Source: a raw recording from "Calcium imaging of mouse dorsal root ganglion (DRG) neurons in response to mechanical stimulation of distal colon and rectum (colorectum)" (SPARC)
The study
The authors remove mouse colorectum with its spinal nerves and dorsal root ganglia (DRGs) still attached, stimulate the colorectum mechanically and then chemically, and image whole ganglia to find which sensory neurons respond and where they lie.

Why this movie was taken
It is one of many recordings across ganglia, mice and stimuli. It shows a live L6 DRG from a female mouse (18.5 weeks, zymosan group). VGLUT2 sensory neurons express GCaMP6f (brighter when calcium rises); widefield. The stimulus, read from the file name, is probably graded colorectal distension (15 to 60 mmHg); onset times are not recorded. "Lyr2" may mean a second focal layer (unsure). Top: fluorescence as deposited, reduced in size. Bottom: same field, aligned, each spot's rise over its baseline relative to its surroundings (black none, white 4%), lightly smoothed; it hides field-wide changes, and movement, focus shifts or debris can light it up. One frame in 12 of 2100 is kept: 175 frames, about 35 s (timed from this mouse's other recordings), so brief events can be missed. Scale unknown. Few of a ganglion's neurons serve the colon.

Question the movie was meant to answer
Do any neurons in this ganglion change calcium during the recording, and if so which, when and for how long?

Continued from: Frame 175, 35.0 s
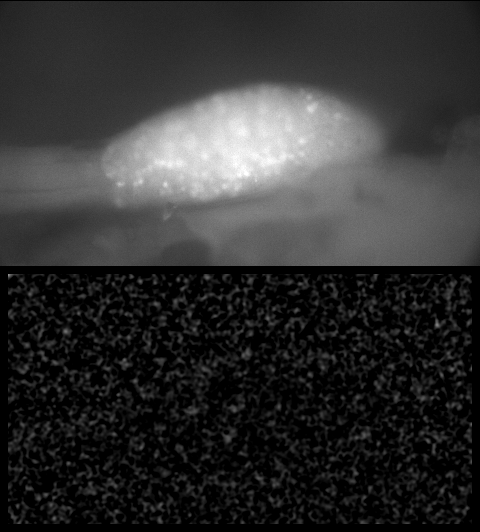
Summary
Sensory neurons in this L6 ganglion carry signals from peripheral tissue to the spinal cord. Spikes reaching a soma admit calcium through voltage-gated channels, and GCaMP6f reports the rise until pumps and stores remove it. One strong neuron near the scattered bright cells fires in repeated bouts: it opens about 12% above baseline and falls quiet by 5 s, bursts at 8.4–9.1 s (about 3%) and 9.7–11 s (4–5%), then at 15.1–16.9 s (about 7%) and 17.1–18.1 s (about 4.5%), and is silent afterwards. All these bouts lie on the same soma. A lower neuron opens about 5% up, is mostly cleared by 6.2 s and probably fires weakly near 11.7–13 s. Its small neighbour is raised at the start and again from about 16 to 19 s (nearly 2%). A third, interior neuron probably rises near 5–8 s, and another small soma from about 33 s to the end. The ganglion is also pulled four times, near 6.4, 12.8, 19.3 and 25.7 s, and held for about 4.8 s each time. Most interior patches and crescents are fixed optical marks, probably dust, revealed by its position.

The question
Partly answered. Yes: the strong neuron, the lower neuron and its neighbour change calcium at the times above; the third neuron and the late small soma probably do. The stimulus can be timed indirectly. Four pulls, the first three growing, match four 5 s steps of 15 to 60 mmHg used in a closely similar preparation (PMC6513768). The same four pulls occur in two other distension recordings examined, one from this ganglion and one from another mouse, and not in two shear-flow recordings of this ganglion. Read this way, no visible neuron follows the steps. The strong neuron is active before the first, fires about 2 s into the first and second, and is silent during the third and fourth. Step times and pressures are inferred, brief responses may fall between sampled frames, and no cell is identified as colonic.

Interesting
1. The strong neuron bursts during the two lower steps but not the two higher ones, and before any step. Low-threshold muscular afferents answered every step in earlier work and high-threshold ones the noxious steps (PMC6513768), so it matches neither. Ongoing discharge, perhaps sensitised by zymosan, or a stretch response that failed could explain this. The pattern is fairly certain; the cause is unknown. Longer recordings with logged pressure, steps in shuffled order, and nerve conduction block would separate them.

2. The strong neuron and the lower neuron's neighbour are raised together at the start, fall together near 3.4–5 s, and are raised together again near 16–18 s. Shared input could do this. Coupling through satellite glia, which colonic inflammation increases in mouse DRG (PMC4602093), seems less likely across this distance. Confidence is low with two coincidences. Cross-correlation over many episodes, focal colon probing and gap-junction blockers could test it.

3. Distension probably moves the ganglion itself, by up to about half a soma's width, and leaves it slightly off its starting position. The movement is certain and its timing strongly suggests the steps. Tension on the nerve might itself excite or silence axons. Logging pressure while filming the nerve, and repeating the steps with the nerve anchored near the ganglion, would test that.

